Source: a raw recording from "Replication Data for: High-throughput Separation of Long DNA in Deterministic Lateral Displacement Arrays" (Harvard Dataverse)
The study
The authors push purified, dye-stained DNA of different lengths through PDMS micropillar arrays (deterministic lateral displacement) and examine how length, concentration and flow speed affect its sideways position. There are no cells or enzymes; transport is passive.

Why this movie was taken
It is one of a set filmed at the array inlet and outlet at several pressures, in two colour channels. The sample mixes phage T4 DNA (166 kbp, 8 µg/mL) and phage lambda DNA (48.5 kbp, 24 µg/mL) in about 1x TE with Pluronic, at 22 °C. It is fed in along one side, next to DNA-free buffer. This is the outlet region at 1000 mbar; mean gap speed is about 8,600 µm/s (inferred from an apparent typo). Flow runs bottom to top (inferred). Grey is widefield fluorescence of YOYO-1-stained T4 DNA (FITC filter); lambda was filmed separately. Pillars are unstained: pitch about 18 µm, gaps 2.8 µm, row shift 1/50. 10x, 1.6 µm/pixel; 148 consecutive frames, 101.7 ms apart, 0 to 14.96 s, exposure 100 ms. Flow start time is unknown. DNA crosses many pillar pitches per frame, so moving molecules are blurred and apparent pattern motion may be aliased. Slight smoothing, fixed contrast, gamma 0.7; brightness is not comparable between movies.

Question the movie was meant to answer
Where across the array width does the T4 DNA lie at the outlet at this pressure, and does its distribution change over the recording?

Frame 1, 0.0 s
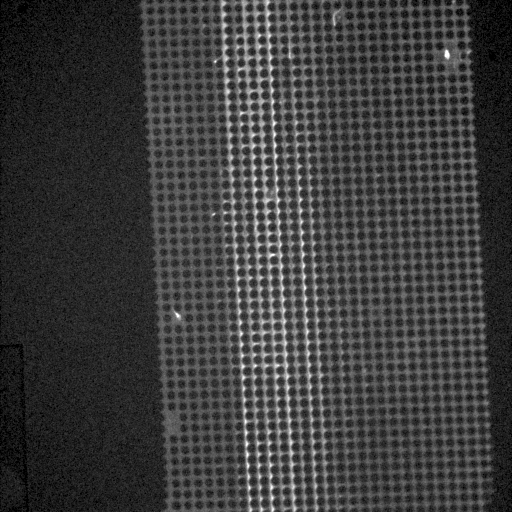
Long, flexible T4 DNA coils are being carried passively through a pillar array that sorts by size. Each row is shifted by one-fiftieth of a pitch, so in normal operation small particles follow the streamlines, while particles above a critical size are bumped by pillars into the next lane and drift sideways. The usual rigid-sphere formula puts that size near 0.6 µm here. A relaxed T4 coil should exceed it, but at this speed shear probably stretches the molecules far faster than they can relax, so their effective size is uncertain. The recording tests where they emerge and whether that position holds.

At present T4 DNA is concentrated in a band from about one quarter to nearly half of the array width from the left wall, with a sharp left edge and a more gradual right edge. Within it, YOYO-1 signal forms continuous threads along the gaps, as expected when molecules cross roughly 48 pitches per frame. The right-hand lanes fade downstream, so the band appears narrower at the top. Weak signal elsewhere may be sparse DNA, free dye or background. A few sharp spots and curved strands must be nearly stationary, and are probably DNA snagged on pillars or small aggregates. One frame cannot show whether the band is steady.

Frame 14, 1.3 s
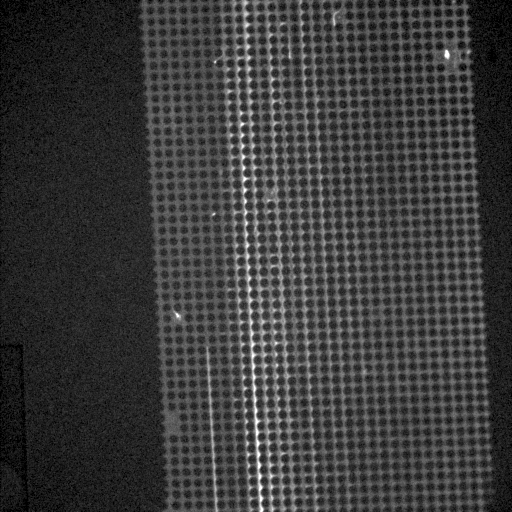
The T4 DNA keeps emerging in much the same part of the array, but its distribution among lanes changes within fractions of a second. The band's left edge stays within about a lane, while signal shared among several lanes becomes concentrated in one lane just inside that edge, spreads again, and then repeatedly returns to about the same lane. Arriving DNA is therefore patchy rather than drifting as a whole. Clumps, uneven feed or interactions between stretched coils are possible causes. The total DNA (32 µg/mL) is probably below overlap, since 400 µg/mL lambda DNA is put at about four times its overlap concentration (PMC10893274), although longer T4 coils overlap sooner.

By 1.3 s a clump of T4 travels outside the band, leaving a straight streak along a single lane about three lanes to its left. The streak rivals a well-loaded lane of the band in brightness, too strong for one fast-moving molecule. It ends mid-field, consistent with entry from upstream shortly before the exposure ended.

Right-hand lanes now carry signal near the top, so the earlier downstream narrowing was transient. The bright spots and curved strands stay in place, supporting snagged DNA or aggregates.

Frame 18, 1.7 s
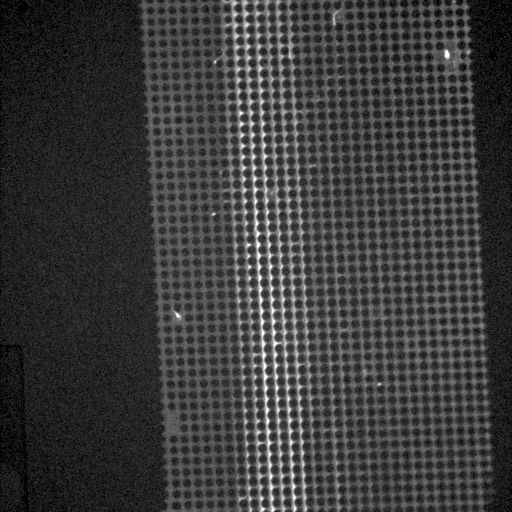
A dense clump of T4 keeps to one lane, about three lanes left of the band. At 1.4 s its streak restarts almost exactly where it stopped before and runs to the top, supporting bottom-to-top flow and a speed of at least 5 mm/s. Holding one lane over about 45 rows fits bumping, but a small particle should switch lanes only about once per 50 rows, so this does not settle its effective size.

The main band is refilled with new molecules almost every exposure, so its changes mainly reflect arriving DNA. The dominant lane fades upstream first, then signal spreads unevenly across several lanes at 1.5 s. By 1.7 s three or four neighbouring lanes carry most of the T4. The strongest upstream lanes lie about one lane right of those nearer the outlet, so newer DNA is entering further right; the left edge hardly moves and the far-right lanes dim. This again suggests patchy delivery.

A new sharp point in the sparse right region at 1.7 s cannot be freely flowing DNA, which would smear. It is several pixels wide, so it is more likely briefly held DNA than a single faulty pixel.

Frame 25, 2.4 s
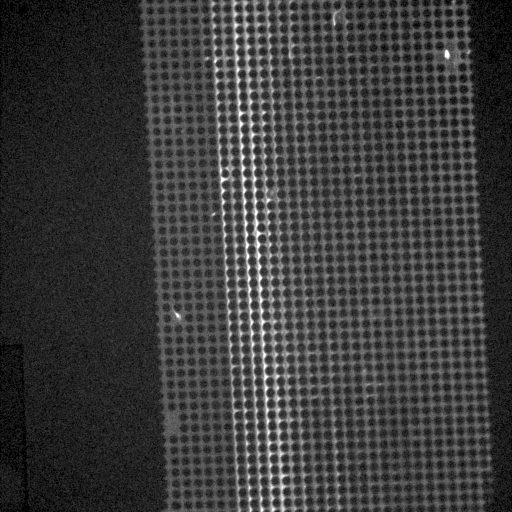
The T4 DNA arrives in pulses, and the stream ends this interval one to two lanes further left. Three or four lanes are heavily loaded at 1.8 s, then signal falls and splits between separate lanes until about 2.2 s, as if a sparser stretch of suspension were passing. By 2.3 s DNA fills the lane just outside the former left edge as far as mid-field; by 2.4 s that lane carries it throughout, while the right-hand lanes dim. Lanes filling from below, as another did at 1.9–2.0 s, further support bottom-to-top flow.

One-fiftieth bumping could move a molecule only about one lane across this field, and molecules here are replaced almost every exposure, so the redistribution was probably set upstream. Clumped supply could explain it, as could elastic stress from stretched, crowded coils disturbing the flow. Given the earlier fluctuations, this is not yet a lasting drift.

The sharp point at 1.7 s is absent from 1.8 s, so any snagging was brief; a detector artefact remains possible.

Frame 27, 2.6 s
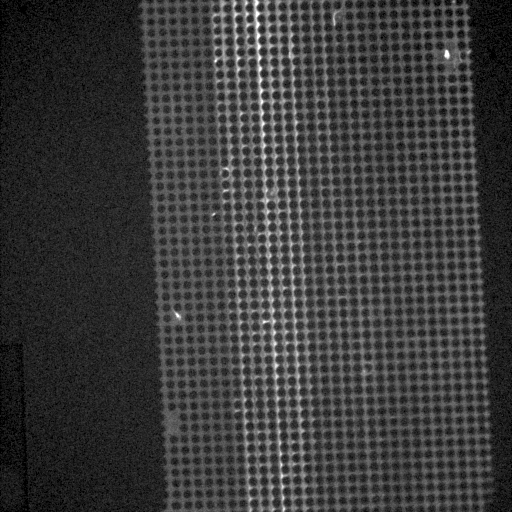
The leftward excursion of the T4 stream does not last: a heavily loaded pulse passes, and sparser DNA spread further right replaces it. At 2.5 s the load is already moving about one lane rightward, and lanes beyond the former right edge gain signal, mostly in the upstream part of the field. By 2.6 s the left-edge lane has largely emptied upstream while still carrying weak signal downstream, so the edge steps right by about one lane. Most YOYO-1 signal has dropped, leaving one stronger lane among several moderately loaded ones.

This reversal within about 0.2 s argues against lasting drift. Bumping cannot readily explain lanes switching both ways so fast, so the incoming DNA probably varies upstream; clumped supply and elastic flow disturbance both remain possible.

As the left-edge lane dims, small arcs of DNA remain around its pillars, probably snagged T4 molecules that flowing DNA had partly masked.

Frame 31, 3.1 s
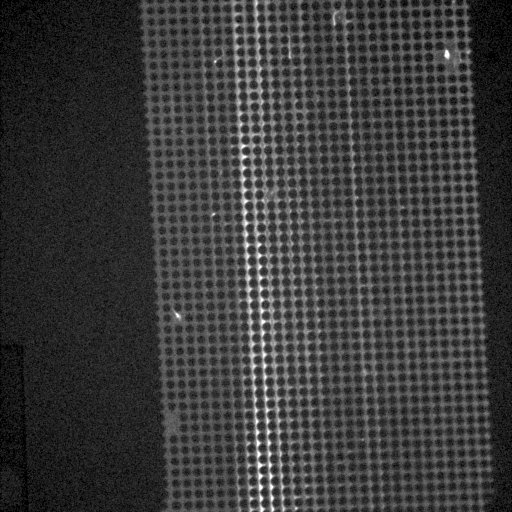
The T4 stream narrows, then its load shifts one to two lanes left as fresh DNA arrives. The former right-hand lanes dim by 2.8 s, leaving about four loaded lanes, with the rightmost dominant. At 3.0 s that lane still carries T4 downstream, but the upstream load already lies further left; by 3.1 s two adjacent left lanes dominate there. This order supports redistribution upstream rather than bumping within the field, though clumped supply and elastic flow disturbance remain indistinguishable.

A probable T4 molecule or clump travels well right of the band, streaking one lane mainly upstream at 3.0 s and further downstream at 3.1 s. T4 therefore strays to both sides of the band.

The left-edge arcs seen at 2.6 s are gone, so that DNA was held only briefly, if snagged. Two short crosswise strands at 2.8 s, absent at 3.0 s, also suggest momentary snagging on pillars. A strand right of the band near the top persists, probably more firmly caught.

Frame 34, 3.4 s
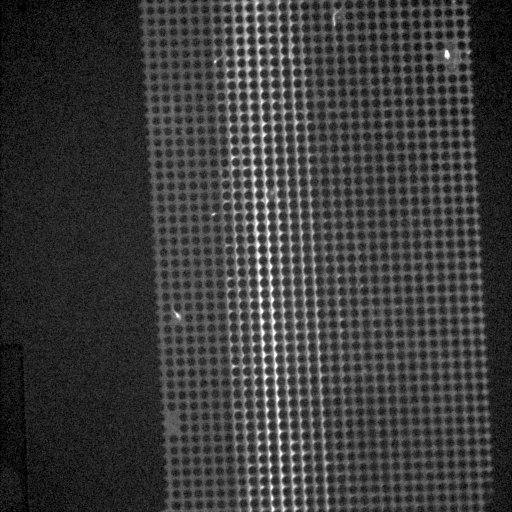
The T4 stream broadens quickly as new DNA arrives, going from two dominant lanes to about seven clearly loaded ones in 0.3 s. At 3.2 s a third lane joins the original pair. By 3.3 s the load divides into several strong threads with weaker lanes between them, and by 3.4 s it is shared more evenly, although two adjacent central lanes still dominate along the field. The left edge reaches about one lane further out, and the right edge is now unusually abrupt.

Bumping pushes molecules only one way, and a T4 coil diffuses much less than one pitch in this time, so neither readily explains widening on both sides. The DNA was probably already spread when it entered this field, through clumped supply or elastic disturbance upstream.

The stray streak right of the band fades by 3.2 s and is gone by 3.3 s, as expected for a passing molecule or clump. The caught, hook-shaped strand near the outlet end keeps its shape and place, so it is held firmly against the flow.

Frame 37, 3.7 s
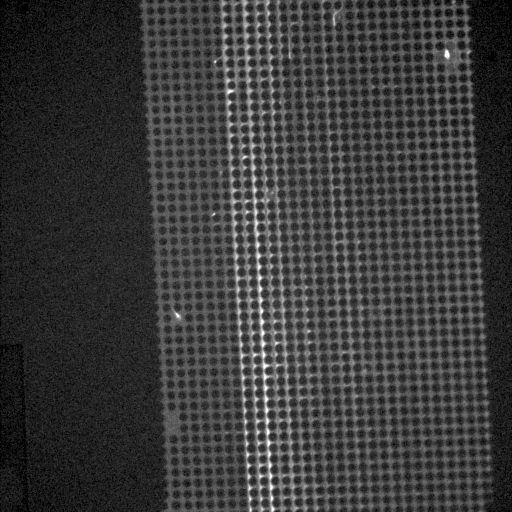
The T4 stream contracts toward its left side: the broad pulse gives way to DNA concentrated mainly in two lanes. At 3.5 s the central lanes still dominate, with a separate thread marking the right edge. By 3.6 s that thread has faded and the load is shared by about four lanes, reaching the left edge upstream. At 3.7 s the left-edge lane and another two lanes over dominate upstream, with a weaker lane between. The left edge barely moves, so the load's one-to-two-lane leftward shift comes largely from lost right-hand lanes. Uneven supply or elastic flow disturbance could both leave neighbouring lanes so unequal. Weak threads and specks further right suggest sparse stray T4.

As the right-hand lanes empty, a straight strand just beyond them near the outlet stands out. It has been in place since the start, partly masked when DNA flowed past it. Its brightest point is the upstream tip, as expected for DNA tethered there with its tail trailing downstream. It spans about two pitches (roughly 37 µm), well within the length of one stretched T4 molecule (about 56 µm before dye lengthens it), though a bundle of several is also possible.

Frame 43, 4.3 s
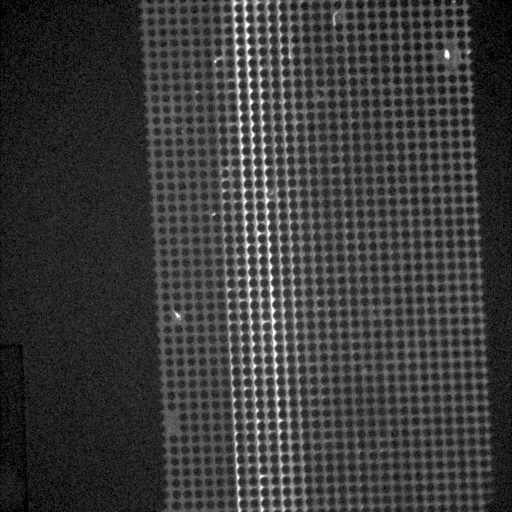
The T4 stream passes through a sparse interval and then reloads. By 3.9 s the two strong lanes have given way to weak signal across many lanes. At 4.0 s one central lane refills upstream; it is bright along its length by 4.1 s, and two or three lanes carry most of the load by 4.2–4.3 s. At 4.3 s DNA also enters one lane beyond the former left edge upstream, while the old edge lane has largely emptied near the outlet. The edge therefore shifts opposite ways at the two ends, which fits successive parcels of differently distributed DNA better than bumping within this field.

A probable stray molecule or clump runs near the left wall, upstream at 3.9 s and further downstream at 4.0 s.

Another stray streak, right of the band, ends at 3.9 s close to a pillar that carries an arc of signal from 4.0 s. The arc persists, though fainter, through 4.3 s, so a passing T4 molecule probably hooked there. If so, this is capture almost as it happened.

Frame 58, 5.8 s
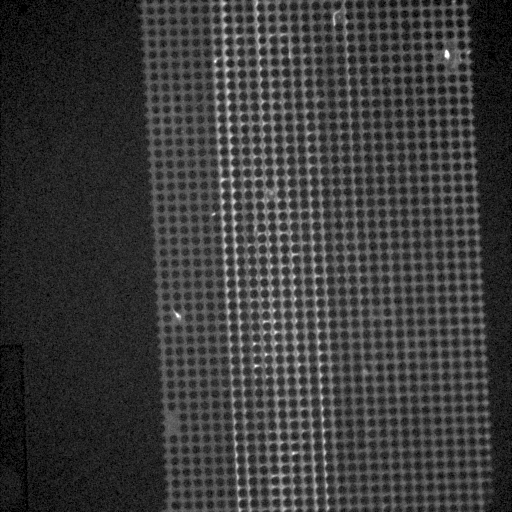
The T4 stream pulses between narrow, heavily loaded states and broad, weaker ones, with no lasting drift. At 4.5 s the load lies in central and right-central lanes upstream, while DNA further downfield is sparser and lies further left. By 4.8 s one lane dominates; signal is then shared among several, until a strong pulse at 5.5 s loads mainly two neighbouring lanes. By 5.8 s that DNA has left, and weaker T4 spans about nine lanes upstream, with a gap just inside the left margin and the rest shared across the centre and right. The left edge lane is loaded throughout, while the right edge extends about two lanes beyond its 4.3 s position.

Widening on both sides again points to DNA already redistributed upstream. Uneven supply explains the changing load, but the changing width suggests that sideways paths also vary, possibly through elastic disturbance.

The arc captured around 4.0 s is no longer distinguishable by 4.5 s, so any hooking was brief. Strands near the outlet remain tethered. Crosswise flecks at 4.5 and 5.8 s are probably momentary snags, and a stray streak runs well right of the band toward the outlet.

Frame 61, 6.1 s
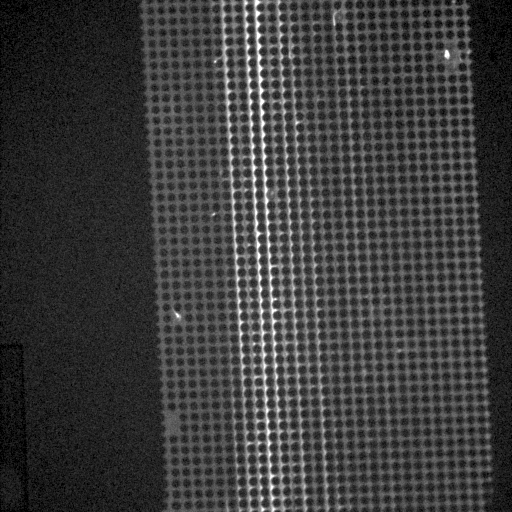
A concentrated pulse of T4 DNA replaces the broad, weak distribution. By 5.9 s both margin lanes have dimmed and the load lies more centrally, with one central lane strengthening upstream. At 6.0 s that lane is heavily loaded into the downstream half of the field, while the lane just left of it and another nearer the left edge are bright mainly upstream. By 6.1 s all three carry strong YOYO-1 signal to the outlet end, while the signal nearest the inlet side is already more uneven.

The arriving DNA largely holds its lanes across about 48 rows, so the narrowing was probably set before this field. The lanes fill one after another rather than together, so the pulse is unlikely to be a uniform surge. It could be a concentrated clump or strand of entangled coils spread over neighbouring lanes; elastic focusing upstream remains possible. The left edge moves only about a lane, giving no sign of lasting drift.

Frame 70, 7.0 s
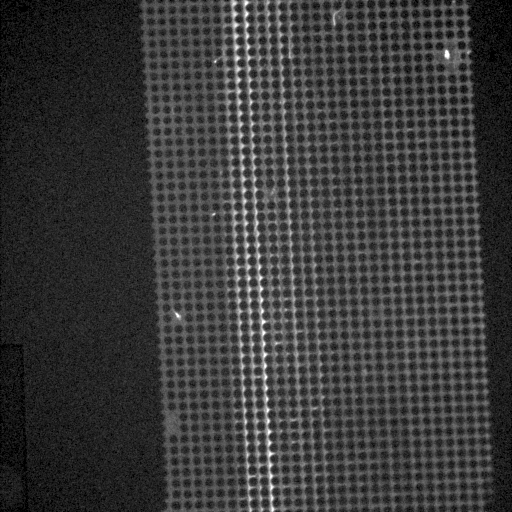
The T4 DNA empties and reloads again, while dense clumps pass outside the band on its left. The concentrated pulse is gone by 6.3 s, leaving weak signal across many lanes that brightens upstream. Fresh DNA fills the left-edge lane and several central lanes by 6.4 s. By 6.7 s the load lies mainly in a lane about two further in. It moves back about a lane by 6.9 s, and at 7.0 s mostly two lanes remain loaded upstream. These reversals again suggest redistribution before this field, with no lasting drift.

A first, fainter streak about two lanes outside the band nearly spans the field at 6.2 s, covering at least 0.7 mm in one exposure. A brighter one next to the left wall reaches mid-field at 6.3 s and continues to the outlet end at 6.4 s, at 5 mm/s or more. Its signal exceeds that of most loaded lanes, suggesting several entangled molecules rather than one. It keeps its lane, about six outside the band. In the companion 100 mbar recordings smaller lambda DNA emerges well to the right of T4, so bumping probably points left, and a larger or stiffer clump may have been bumped further. The snagged DNA it passes stays in place.

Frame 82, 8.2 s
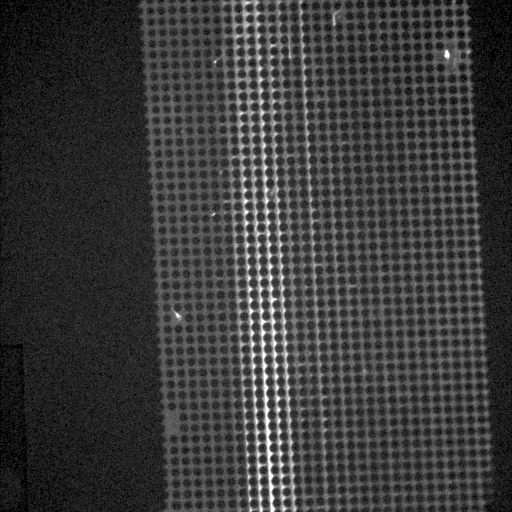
The T4 DNA again goes from a narrow stream to a broad, weak one and back within about a second. Two lanes carry most of the load until about 7.4 s, when the left one dominates. By 7.8 s weaker YOYO-1 signal is shared among six or seven lanes. DNA then gathers toward the right-central lanes, and by 8.2 s three or four adjacent lanes are heavily loaded, most strongly upstream. A separate thread two or three lanes to their right runs through the downstream half. The left edge stays within about a lane, so the load shifts inside a nearly fixed envelope, still without lasting drift.

At 8.0 s several crosswise flecks appear together in the left part of the stream near the outlet, and most are gone by 8.2 s. DNA was probably caught briefly across several pillars, perhaps as an entangled clump, but local sideways flow is also possible. A faint streak near the right wall at 7.8 s is probably a stray T4 molecule. The longer-lived snagged strands remain in place.

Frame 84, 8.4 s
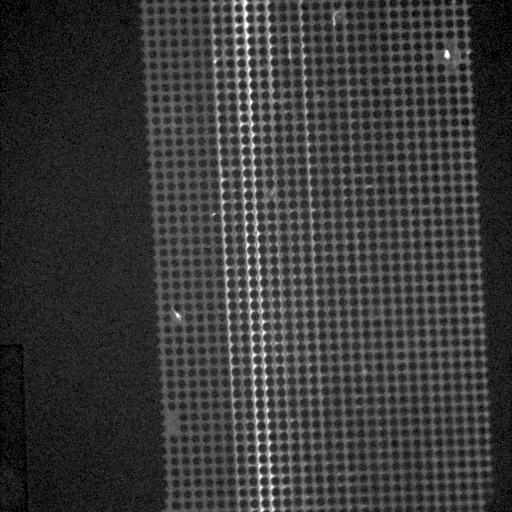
The heavily loaded T4 pulse washes through, and the DNA behind it is sparser and split between lanes. At 8.3 s the strong load has reached the outlet end in about the same dominant lanes it occupied upstream at 8.2 s, while the right-hand lane of the stream has already emptied upstream. By 8.4 s two adjacent lanes still dominate, more weakly, and a second thread runs one to two lanes outside the former left edge, separated by a dimmer lane. Because the pulse held its lanes across the field, this widening was probably set before it. Uneven supply and elastic disturbance both remain possible, and the shift is too brief to count as drift.

The separate right-hand thread vanishes downstream at 8.3 s, while weak signal lies further upstream in what looks like the same lane; by 8.4 s the downstream part is lit again. Successive T4 molecules or clumps probably followed one path.

A crosswise fleck at 8.3 s is gone by 8.4 s, consistent with a brief snag.

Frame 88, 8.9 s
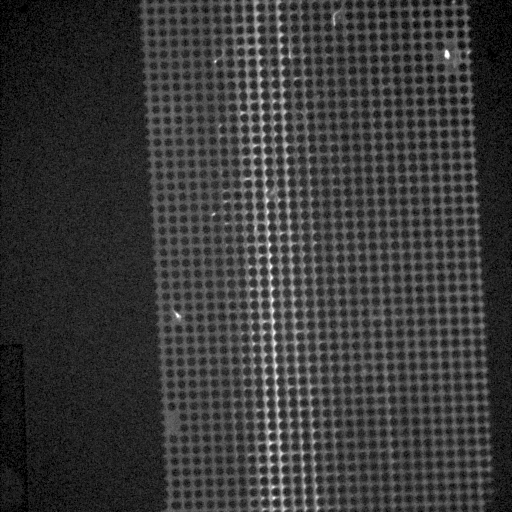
The T4 stream broadens and weakens, then gathers again one to two lanes further right. At 8.5 s two lanes still carry a strong load toward the outlet, but upstream the DNA is already shared with lanes to their right. By 8.7 s four or five lanes are loaded, and by 8.8 s weak signal spans about seven, with the strongest upstream lane near the right side. At 8.9 s one central lane dominates upstream and two lanes carry most of the load near the outlet. The left-edge thread is lost early and the edge ends about two lanes inward. Upstream lanes changing first again favours redistribution before this field, though clumped supply and elastic disturbance remain unresolved.

Crosswise flecks and small arcs multiply around left-side pillars at 8.8 s. At least one appears to keep its place at 8.9 s, favouring DNA snagged for about 0.1 s or more over passing sideways flow alone. The rightward shift is within the earlier fluctuations, so it is not yet lasting drift.

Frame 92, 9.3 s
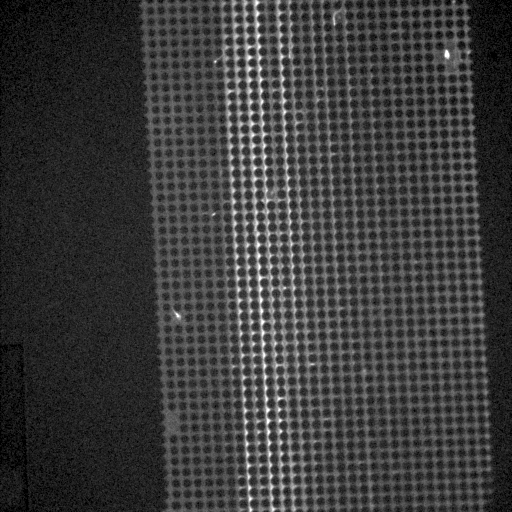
The T4 DNA arrives as successive loaded parcels, and its stream returns about two lanes leftward, reversing the rightward shift seen at 8.9 s. At 9.0 s one central lane dominates, and a separate thread about three lanes to its right is strong mainly in the upstream half; by 9.1 s that thread reaches the outlet end. Also at 9.1 s, strong signal in the dominant lane stops sharply a few rows short of the outlet, probably the front of a dense parcel or clump caught as the exposure ended. By 9.2 s that lane is bright to the outlet, while a lane further left has filled upstream. At 9.3 s DNA fills this left-edge lane throughout.

Lanes again fill from upstream, favouring redistribution before this field; uneven supply and elastic disturbance remain unresolved. The left edge stays within its earlier range, so there is no lasting drift.

Most left-side crosswise flecks are gone by 9.1 s, consistent with brief snagging. Weak threads right of the band suggest stray T4.

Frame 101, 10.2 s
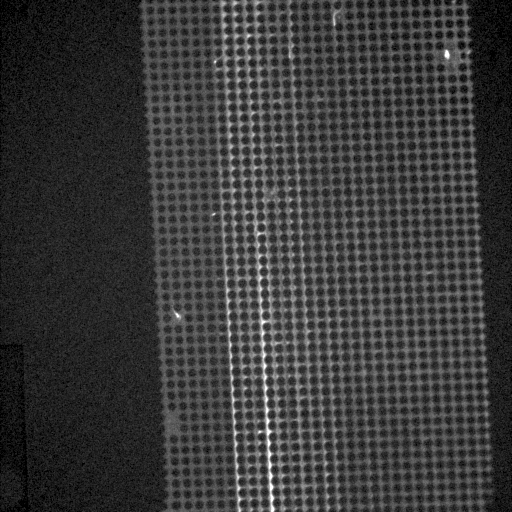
The T4 DNA continues to arrive in separate parcels, and the load repeatedly changes lanes without lasting drift. By 9.4 s it gathers in two adjacent central lanes; at 9.6 s it is split between two lanes with weaker ones between, and by 9.8 s one central lane dominates. DNA then concentrates in two adjacent lanes near the left side by 10.0 s. At 10.2 s the downstream half is sparse, while fresh DNA fills one strong lane from the inlet side to about mid-field. A weaker thread lies one lane outside the 9.3 s left edge, within its earlier range. This again favours patchy delivery, though elastic disturbance remains possible.

Meanwhile, a probable dense T4 clump passes about three lanes left of the band. Its streak nearly spans the field at 9.8 s and resumes near the outlet at 9.9 s in the same lane. It covers roughly 0.7 mm in one exposure, about 7 mm/s, approaching the expected gap speed and suggesting little delay at the pillars.

Crosswise flecks at 9.8 s mostly vanish by 10.0 s, consistent with brief snagging; longer-lived strands remain.

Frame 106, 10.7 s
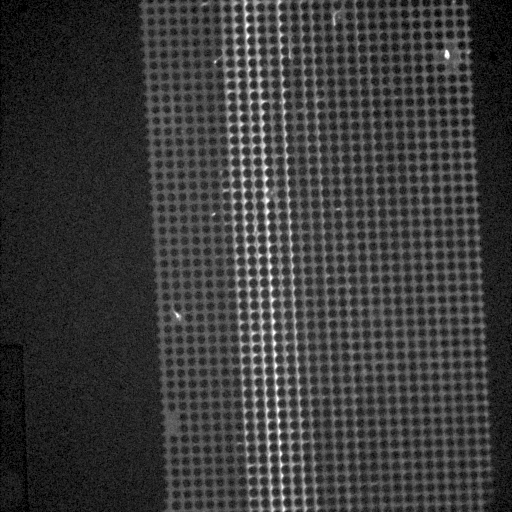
The T4 DNA continues to arrive as parcels that keep their lanes through the field but enter with a changing distribution. By 10.3 s the strong lane that reached only mid-field at 10.2 s is bright to the outlet. At 10.4 s another thread strengthens about three lanes to its right, mainly upstream. By 10.5 s it is bright in the outlet half too and fading near the inlet side, as expected for DNA carried along one path.

The original central lane strengthens again toward the outlet at 10.6 s, while the load upstream is already shared among about four lanes. By 10.7 s the dominant upstream lane lies one further right, and weak lanes beyond the right margin have dimmed. The left edge sits about one lane inward of its 10.2 s position, within its earlier range, so this is not lasting drift. Uneven supply and elastic disturbance remain unresolved.

A crosswise fleck at the left margin holds its place from 10.6 to 10.7 s, probably briefly snagged DNA; the longer-held strands remain.

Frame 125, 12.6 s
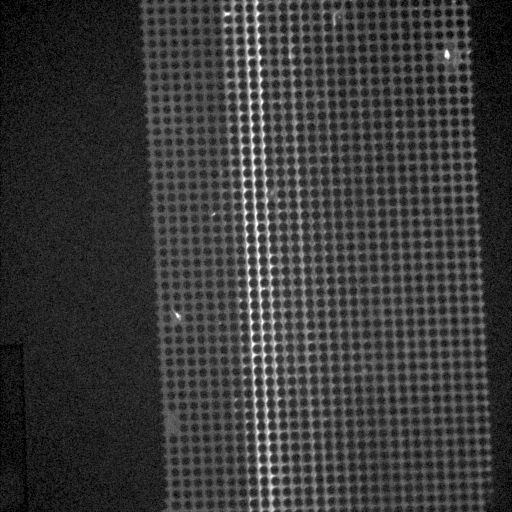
The T4 DNA goes through two more cycles between concentrated and spread-out arrivals, ending as one of its narrower streams without lasting drift. One central lane dominates at 11.0 s, then the load is shared among about five lanes at 11.3 s and weakens across them by 11.6 s. At 12.0 s a left-central lane dominates, with weaker lanes extending well to its right upstream. By 12.3 s most of that signal has gone, and by 12.6 s two adjacent left-central lanes carry most of the T4 along the whole field.

The left edge stays within about a lane throughout, while the right side empties and refills. The typical exit position therefore seems stable even though the load within it is not. Uneven supply and elastic disturbance upstream remain unresolved. At 10.9 s a fainter clump runs nearly the whole field in one exposure, about four lanes left of the band, so occasional T4 still exits well outside it.

A strand caught left of the stream near the outlet, in place since the start of the recording, is still held at 11.6 s and gone by 11.7 s, and it does not return. That DNA probably slipped off its pillar or broke. New bright points at the left margin near the outlet at 12.6 s may be fresh snags; other caught strands remain.

